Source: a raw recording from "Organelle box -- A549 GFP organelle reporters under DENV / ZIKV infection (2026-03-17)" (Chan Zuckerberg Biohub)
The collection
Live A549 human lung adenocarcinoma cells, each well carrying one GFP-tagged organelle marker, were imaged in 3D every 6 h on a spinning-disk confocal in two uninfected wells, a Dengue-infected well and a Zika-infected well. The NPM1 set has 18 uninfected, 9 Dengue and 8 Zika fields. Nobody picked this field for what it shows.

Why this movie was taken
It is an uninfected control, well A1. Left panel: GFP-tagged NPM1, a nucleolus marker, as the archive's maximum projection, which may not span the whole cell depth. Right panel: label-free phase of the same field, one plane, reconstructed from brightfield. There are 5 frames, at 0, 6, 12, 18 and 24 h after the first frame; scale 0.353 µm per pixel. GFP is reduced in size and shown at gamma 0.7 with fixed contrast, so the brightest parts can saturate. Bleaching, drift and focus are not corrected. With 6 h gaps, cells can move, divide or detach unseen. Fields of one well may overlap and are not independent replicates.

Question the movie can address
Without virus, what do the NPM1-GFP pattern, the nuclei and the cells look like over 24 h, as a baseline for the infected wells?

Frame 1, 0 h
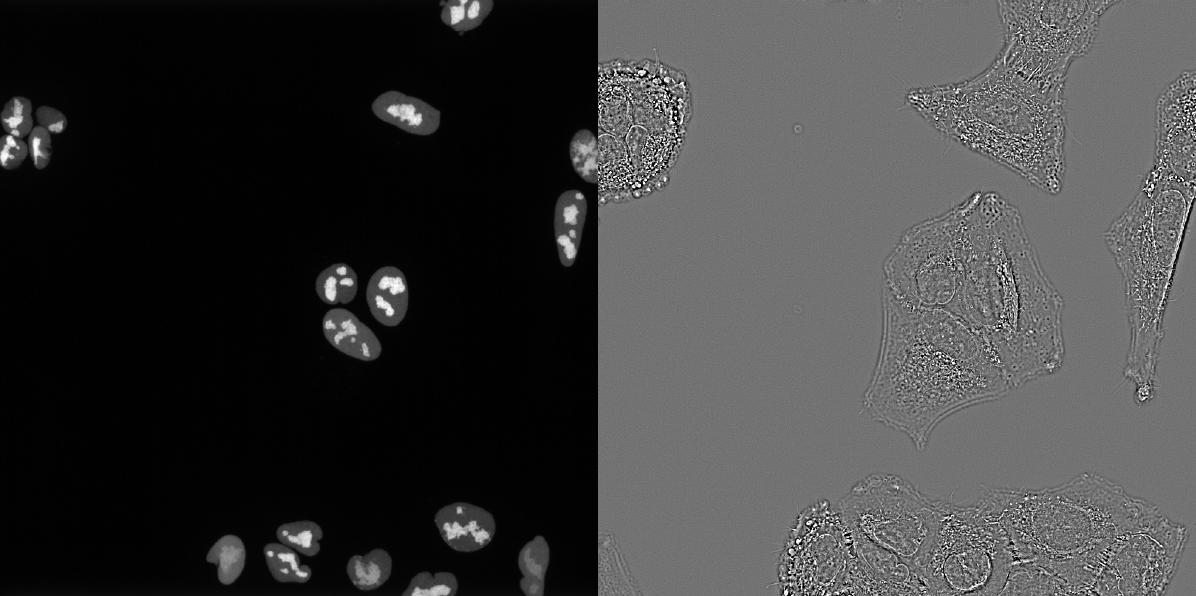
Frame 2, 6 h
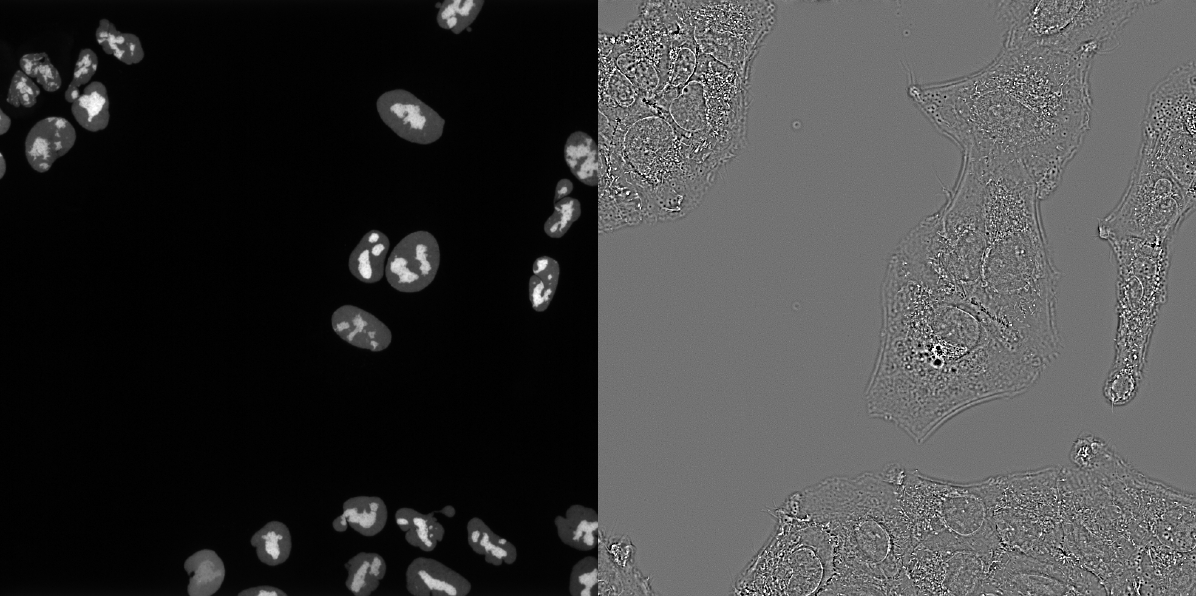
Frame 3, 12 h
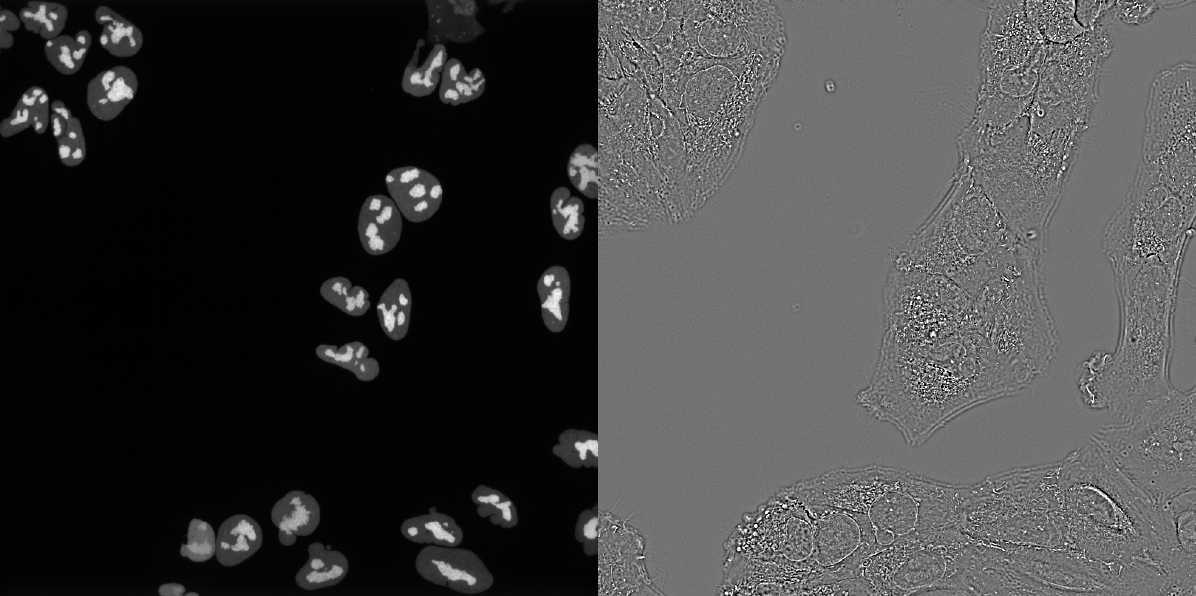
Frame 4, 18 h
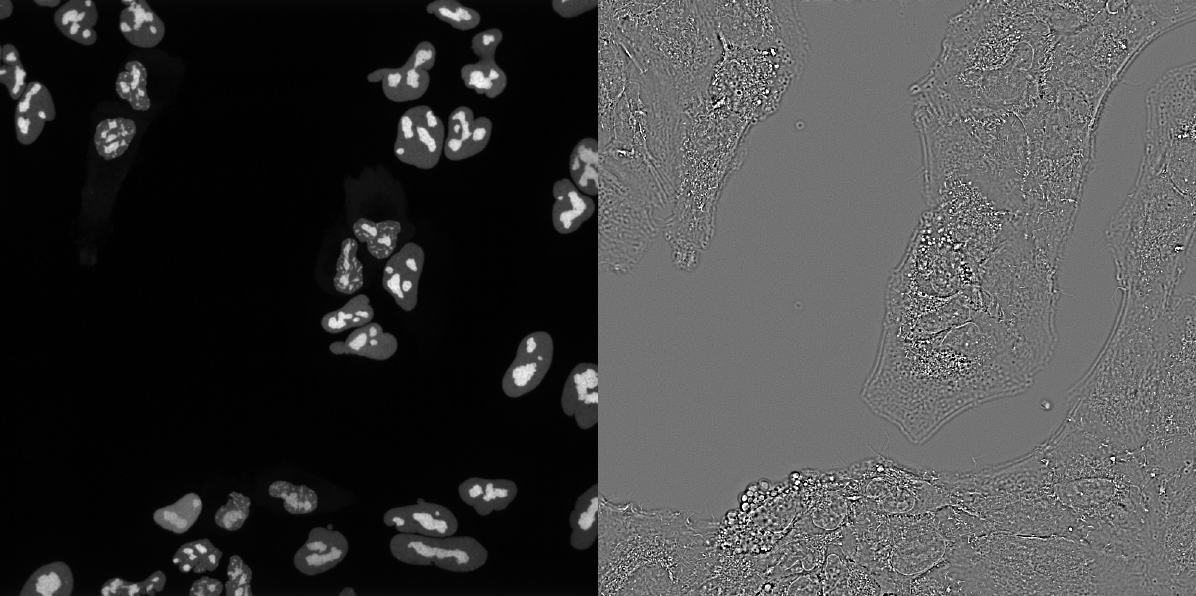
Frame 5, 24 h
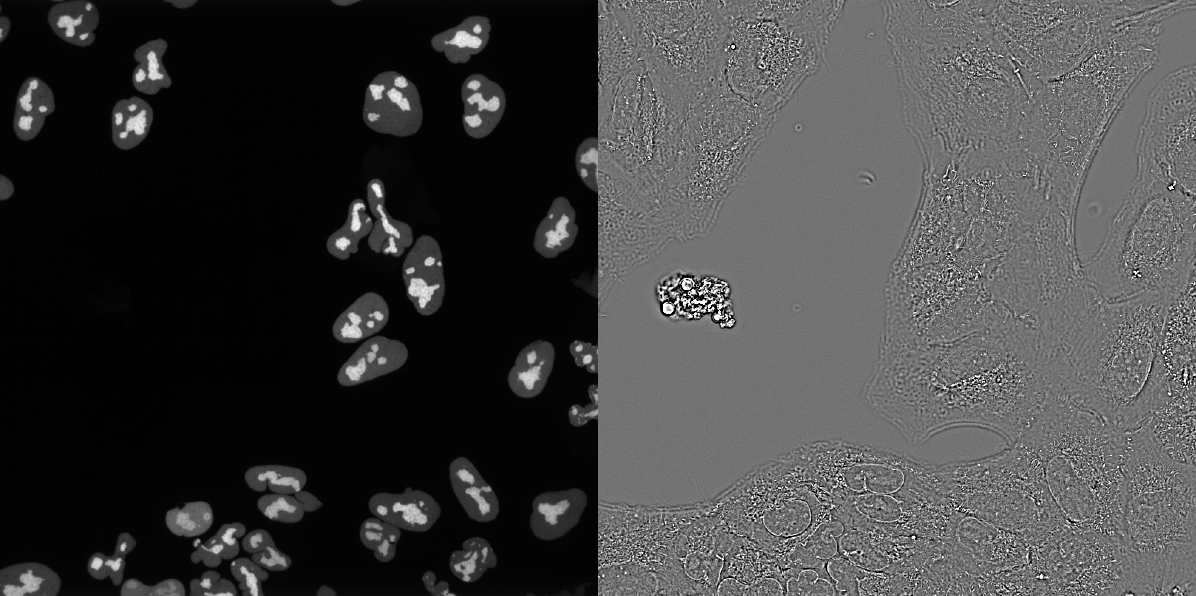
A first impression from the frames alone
A persistent nucleus has high nucleoplasmic and weak nucleolar NPM1 without viral infection. Frames: a nucleus of this appearance occupies the island margin in every frame, with a bright nucleoplasm and faint but distinct nucleoli. Its cell carries vesicles or blebs that increase by 18 h and have gone at 24 h, when the cell is flat. Established: reduced rRNA synthesis or altered NPM1 interactions shifts NPM1 into the nucleoplasm. Inference: this could be a long-lived low-biogenesis, arrested or stressed state. It survives the movie and resembles a phenotype one might attribute to virus. Identity across gaps is probable, not proven.

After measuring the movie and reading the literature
A minority of cells keep NPM1-GFP outside nucleoli
In about 7% of nucleus sightings in uninfected wells (35 of 498), the nucleolar marker NPM1-GFP is spread through the nucleus instead of concentrated in nucleoli; this nearly all-or-none pattern also occurs in the virus wells and may be a variant of the reporter line, but its cause was not tested.

The cause is untested: these movies hold no genotype, no untagged NPM1 stain, no rRNA-synthesis or stress marker, and no z-stack. What is seen is firm. One nucleus at the outer margin of the lower island keeps bright nucleoplasm and weak nucleoli in 5 of 5 frames. Its linearised nucleolus-to-nucleoplasm ratio is 1.6-1.95 against field medians near 5, with ordinary total GFP and no saturation. It is probably one cell throughout, although an automatic nearest-neighbour link failed at 12-18 h. Its blebs come and go, but its ratio hardly changes.

It is not unique. In four uninfected fields, 35 of 498 nucleus-observations look the same, at least 12 nuclei; infected wells give 15 of 159. Five of six fields have such nuclei; one has none. The uninfected ratios are bimodal. None of the filtered nuclei falls between 2.14 and 2.81, but a few edge-cut or very dim objects do, infected wells have two intermediates, and early-G1-like nuclei overlap in ratio and were separated by a cut chosen after seeing the data.

Is it arrest or stress? NPM1 release is a recognised stress sign, and low nuclei are smaller, with less total GFP, fewer segmented nucleoli and weaker phase contrast, which fits that view. Against it, intermediates are rare and nucleoli stay irregular with a normal area fraction. Two low cells elsewhere in well A1 appear to divide and are followed by low nuclei. Both are in one field, one may be a failed cytokinesis, and 6 h gaps leave descent inferred. Of 182 linked high nuclei none became low; of 11 low links, three read low-to-high, and all three look like mislinks when viewed. Clustering of low nuclei, expected of clones, depends on that same field.

I favour reporter variation at about 60%: some cells carry tagged NPM1 that binds nucleoli poorly. The nearest paper opened, PMC3902904, describes EGFP-B23.2, lacking the C-terminal domain, in both nucleoplasm and nucleolus. Tagged pools can carry mixed alleles, but how this line was made is not recorded. A real stress or arrest state (15%) and a heritable change in endogenous NPM1 (15%) remain open. A maximum projection missing the nucleolar plane could lower the ratio; ordinary total GFP and the flat cell at 24 h make that unlikely (7%), not excluded.

Antibody to untagged NPM1 and sequencing of sorted low cells would decide. Until then, such nuclei are a baseline caution: they occur without virus and should be counted before nucleoplasmic NPM1 is read as infection. No paper accompanies the data and my searches found no report of this minority.

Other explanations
1. Arrested or nucleolar-stress state (about 15%). For: NPM1 release is a recognised stress sign; the target shows no visible division in 24 h; smaller nuclei, fewer nucleoli and weaker phase contrast in the class. Against: few intermediates, irregular nucleoli, two apparent divisions of other low cells, no coupling to blebbing. The target itself could still be arrested.

2. Heritable proliferating state that changes endogenous NPM1 partition (about 15%). Same pixels as the leading explanation; needs an antibody to untagged NPM1 or sequencing.

3. Focus, projection or thickness artefact (about 7%). A maximum projection that misses the nucleolar plane, or a thick nucleus, could lower N/P. Against: ordinary total GFP, contrast unchanged in the flat cell at 24 h, normal neighbours, same pattern in 5 of 6 fields. z-stacks not available, so not excluded.

4. Early G1 or mitotic redistribution (about 3% for the target). Early-G1-like nuclei reach N/P 1.84-2.14 but with P 32-35, speckles and haze; the target keeps P 50-66 for 24 h.

5. Virus: not needed, since the pattern occurs in wells labelled uninfected.

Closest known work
Nearest: PMC3902904 (opened by passages): EGFP-Flag B23.1 in HeLa is mainly nucleolar, B23.2 (lacking the C-terminal domain) is in nucleoplasm and nucleolus, B23.3 nucleolar with clear nucleoplasm. Similar distribution as described in text (figure not seen); differs in transient transfection of defined isoforms. Left as new: only that a minority with this look exists in this A549 reporter line, persisting over hours.
PMC5383266 (opened by passages): localisation of fluorescent NPM mutants depends on mutation and on endogenous/exogenous NPM; mutants there go largely to cytoplasm.
PMC5133708 (opened by passages): stress moves NPM1 to nucleoplasm within minutes, nucleolar intensity falling to 60% after 500 uM H2O2; induced and acute.
PMC11037917 (opened by passages): split-mNeonGreen pools and clones carry wild-type, indel and mutated-tag alleles; supports plausibility only, not NPM1.
PMC5707013 (abstract only): R2 isoform lacks the nucleolar localization domain.

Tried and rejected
Saturation: none in the target; 9% of high nuclei saturate, which understates their N/P. Bleaching or display drift: field median P falls 38 to 33, target stays 50-66. Mask dependence: percentile ratio agrees. Blebbing as cause: ratio unchanged after flattening. General clustering: one field only. Phase nucleolar contrast: weaker in low nuclei, against my reading, though single-plane texture limits it. Unfiltered gap: a few edge-cut or dim intermediates. Low-to-high links: three, all judged mislinks by eye.

